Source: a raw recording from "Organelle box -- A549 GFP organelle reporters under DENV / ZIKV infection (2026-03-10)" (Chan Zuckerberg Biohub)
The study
Live A549 human lung adenocarcinoma cells, each well carrying one GFP-tagged organelle marker (NPM1, H2BC21, ACTB, SLC3A2 or G3BP1), were imaged in 3D every 6 h on a spinning-disk confocal, either uninfected (two wells), with Dengue virus or with Zika virus.

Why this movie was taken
It is one of 16 fields from the Dengue well (C4) of the SLC3A2 set; Zika (D4) and uninfected (A4, B4) fields share its layout, timing and fixed contrast. The collection allows a marker to be compared across conditions; this field was not chosen for what it shows. Left: GFP-tagged SLC3A2, a plasma membrane marker, as a maximum projection that may not span the cells' whole depth (gamma 0.7; brightest parts can saturate). Right: label-free phase of the same field, one plane. Scale 0.353 µm per pixel. Only 4 frames, at 0, 6, 12 and 18 h after the first; filming began a few hours after virus was added, exact delay and dose not given. No channel shows which cells are infected. Cells can move, divide or detach unseen between frames. Bleaching, drift and focus are uncorrected, and fields of one well are not independent replicates.

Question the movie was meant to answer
Do the SLC3A2 signal, cell shape, cell number or phase appearance change over 18 h in this Dengue-exposed well, and does any change differ from uninfected or Zika wells?

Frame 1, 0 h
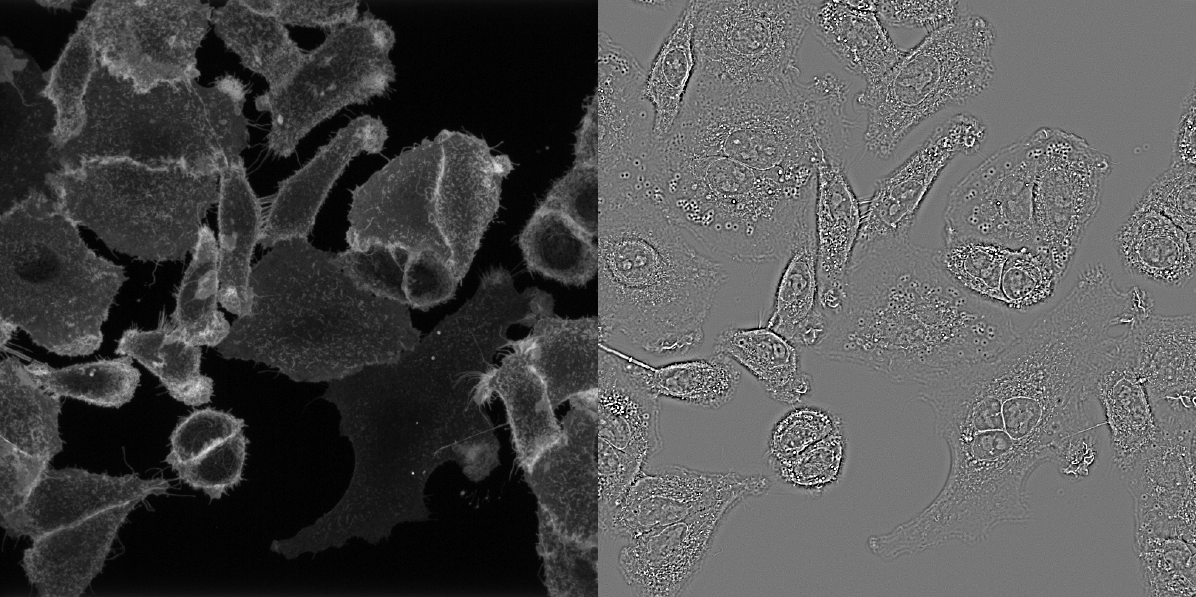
These A549 cells carry GFP on SLC3A2 (CD98 heavy chain), a glycoprotein made in the ER and sent through the Golgi to the plasma membrane. In other work, it partners with light chains such as LAT1 to import amino acids, and it binds β1 integrins [PMC10562705]. Dengue virus replicates on ER membranes and leaves through the same secretory route, so infection could disturb SLC3A2 delivery; it could also raise its expression, since Slc3a2 transcript rises under ER stress [PMC6310261].

At this first time point the cells look largely intact and attached, in a subconfluent mix of broad, flat cells and narrow, spindle-shaped ones. SLC3A2 outlines their surfaces, including short curved ridges that are probably microvilli, and fine fibres linking two elongated neighbours. It is strongest where membranes meet or fold, as expected when more membrane is stacked in the projection. A compact, rounded pair divided by a bright interface may be sister cells, but both already have interphase-looking nuclei, so a division need not be recent. One very spread cell has little signal and three nuclei, so thin membrane, low expression or both may explain its dimness. Many cells hold round, vesicle- or droplet-like bodies in phase. None of this identifies infection: the virus was already present, and such variety is common in A549 cultures.

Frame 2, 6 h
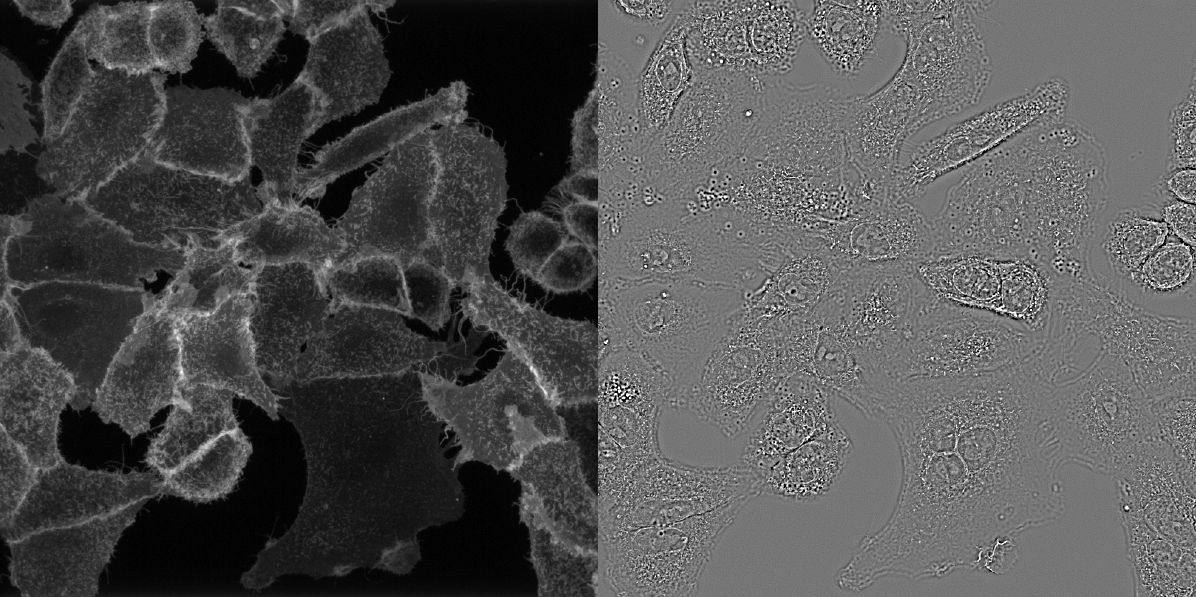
The cells have moved, spread and closed gaps, turning scattered cells into a more continuous sheet; covered area rises from about 64% to 76% of the field. SLC3A2 now marks many new cell-cell borders through the middle of the field, where facing and overlapping membranes add their signal. Crawling and spreading, driven by actin and integrins, probably account for much of this. Division may also have added cells: at the top, two smaller cells, each with a nucleus, share a straight border where one broad, single-nucleus cell sat, and two flat cells lie about where one broad central cell was. Six hours is too long to tell daughters from arrivals.

The compact pair stays together and has flattened somewhat. The dim giant cell has broadened and lost most of its long upper arm, by withdrawal or under advancing neighbours, and keeps its three nuclei. It remains roughly 40% as bright as a flat neighbour after reshaping, which favours low SLC3A2 per membrane area, though thinness may still contribute.

SLC3A2 still decorates surface ridges and edge fibres, with no obvious perinuclear build-up, so gross delivery looks intact. Widespread rounding or loss is absent, but that does not exclude infection.

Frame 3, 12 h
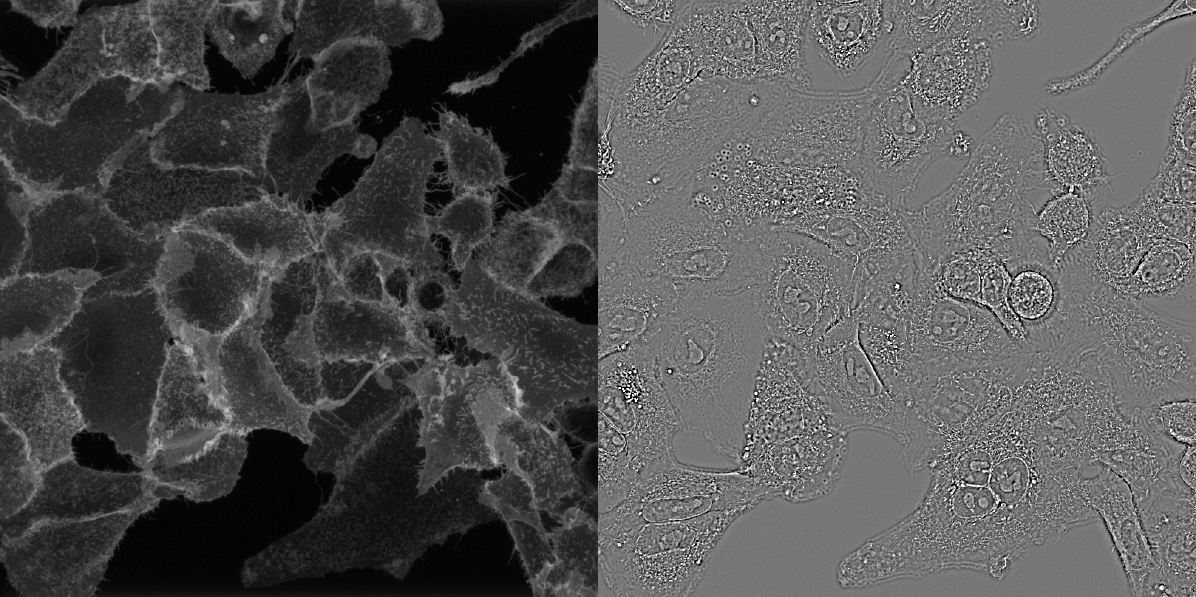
The cells keep rearranging, and many are now packed closely enough to overlap. Smooth, broad bands of SLC3A2 have appeared along several central borders, probably thin lamellae lying over or under a neighbour so that their membranes add in projection. Gaps between the central cells have closed, while the multinucleate cell has narrowed and been partly overlapped by its neighbours, and open ground remains beside it.

A division has probably just finished: where the right-hand cell of a broad, adjoining pair lay, two small, spiky cells now sit joined by a narrow neck, within the old cell's outline. The neck looks like an intercellular bridge and the spikes like retraction fibres left by rounding. The spindle-shaped cell that lay beside that pair has left its place.

Beside the compact central group, a third cell about 16 µm across is round and refractile in phase, with a smooth edge, no blebs and no visible nuclear outline. This favours mitotic rounding over death. Its dark SLC3A2 centre probably means the projection misses much of its height.

SLC3A2 still marks borders and microvillus-like ridges, without obvious perinuclear retention. One rounded cell is not evidence of a Dengue effect.

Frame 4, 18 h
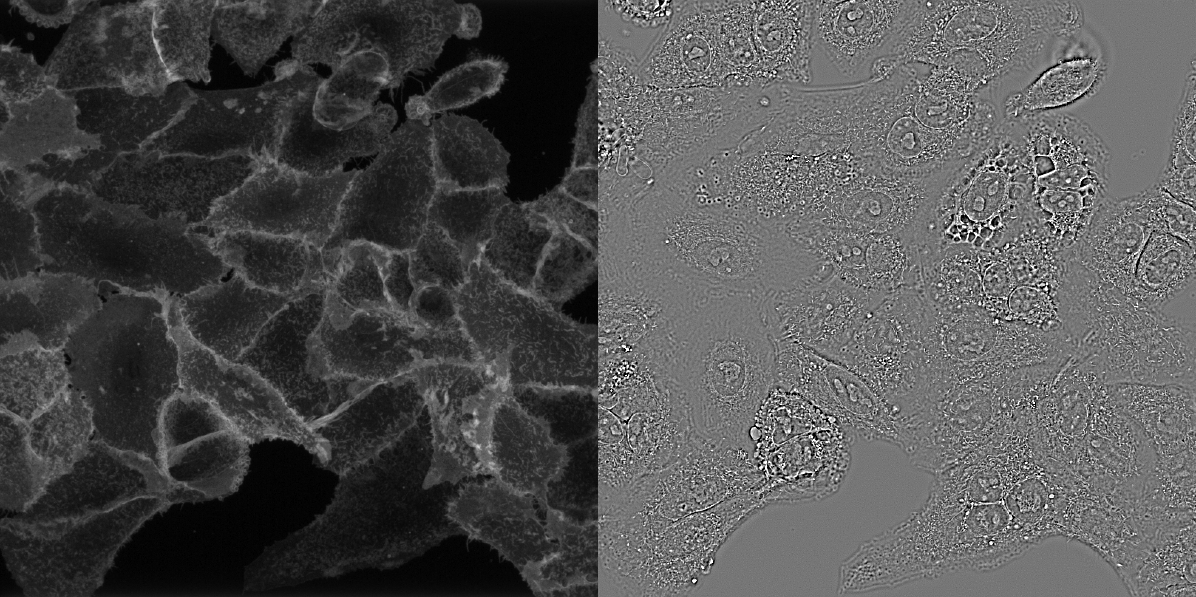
The sheet keeps rearranging, and the central cells now meet along narrower, straighter SLC3A2 borders as many of the broad overlaps resolve. Microvillus-like texture persists without obvious perinuclear retention. Mean surface signal is about 13% lower than six hours earlier, which could reflect spreading, focus, bleaching or less SLC3A2.

The two spiky cells have spread into flat neighbours sharing a straight border, as daughters respreading would. Where the refractile cell was, two cells now lie beside the older compact pair, making four cells where there were three. The rounded cell therefore probably divided, though an arrival cannot be excluded.

Phase shows the clearest change: three adjoining cells beside the open ground, the two probable daughters and their broad neighbour, now contain coarse, sharply edged bodies about 2–6 µm across, packed around intact nuclei. They may be swollen endosomes, ER-derived vacuoles or droplets. None was visible in these cells before, so they formed within six hours. Near the lower gap, two neighbours have contracted into a compact, lobed mass with bright SLC3A2 rims and at least one clear bleb, but their nuclei remain outlined; this may be stress, early death or simple rounding. Dengue could contribute, but crowding, division or ordinary stress could too; infection labelling would be needed to separate these.

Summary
A549 cells make SLC3A2 in the ER and deliver it through the Golgi to the surface. In other work it supports amino-acid import and integrin signalling [PMC10562705], and Dengue uses the same secretory route. Here GFP-tagged SLC3A2 mainly reports the shape and stacking of plasma membrane. At 0 h, flat and spindle-shaped cells left much open ground. By 6 h they had moved and spread, joining along many new borders. At 12 h the centre was crowded and neighbours overlapped in broad bands; by 18 h many of these had resolved into narrower borders. Actin-driven crawling and contact formation probably explain most of this, and division very probably added cells: a broad cell was replaced by two spiky cells joined by a bridge at 12 h, and a rounded cell by two flatter ones at 18 h. Microvillus-like texture persisted without obvious perinuclear retention, so gross delivery seemed intact. One trinucleate cell remained attached and dim throughout. Only at 18 h did three adjoining cells fill with coarse bodies in phase, while a pair near the lower gap became compact again, with a clear bleb. Most other cells stayed spread.

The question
Yes for change within this field; only suggestively for a difference from uninfected cells, and not for Dengue rather than Zika. Covered area rises from 64% to 82%, but it also rises in three uninfected fields (for example 38% to 62%) and a Zika field (67% to 78%), so gap closure and packing are ordinary growth and spreading. Two features differ. Coarse bodies appear in this field and another Dengue field at 18 h, and a Zika field then shows angular clear spaces, some perhaps between cells; the three uninfected fields show nothing similar at any time. From 12 to 18 h, mean SLC3A2 signal over covered area falls 11–13% in the two Dengue fields and the Zika field, against changes of −1% to +3% in the uninfected ones. A bleaching rate shared by all wells would not explain that, but focus, illumination or other differences between wells could. With few fields, one well per virus and no infection label, neither difference can be assigned to infection. Replicate wells, blinded scoring of all fields and single-cell infection staining are needed.

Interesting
1. The trinucleate cell stays dim through several shape changes (0–18 h), at roughly a third to two-fifths of a flat neighbour's signal at 0–6 h. It may carry less SLC3A2 per membrane area, perhaps after failed cytokinesis. I am confident of the dimness, less so of the cause. Normalising SLC3A2 to a general membrane dye, with DNA staining, would test this.

2. The coarse bodies form within six hours in two probable daughters and their neighbour, and have no obvious matching SLC3A2 rings. In other work, Zika infection forms extensive ER-derived vacuoles [PMC6971992], so a flavivirus effect is plausible here. Missing rings mildly favour ER vacuoles or droplets over compartments recently formed from plasma membrane, but the projection could hide internal rings. Confidence is low. Single z-planes, lipid, ER and endosome markers, and viral NS3 or dsRNA staining could distinguish them.

3. The pair near the lower gap is compact at 0 h, flatter at 6–12 h and compact again at 18 h, probably the same two cells. They may have contracted under stress, but their nuclei remain outlined and a compact pair elsewhere in this well lasts for hours. Identity is moderately likely, the cause unknown. Imaging every 10 min with a caspase reporter, then infection staining, would test this.

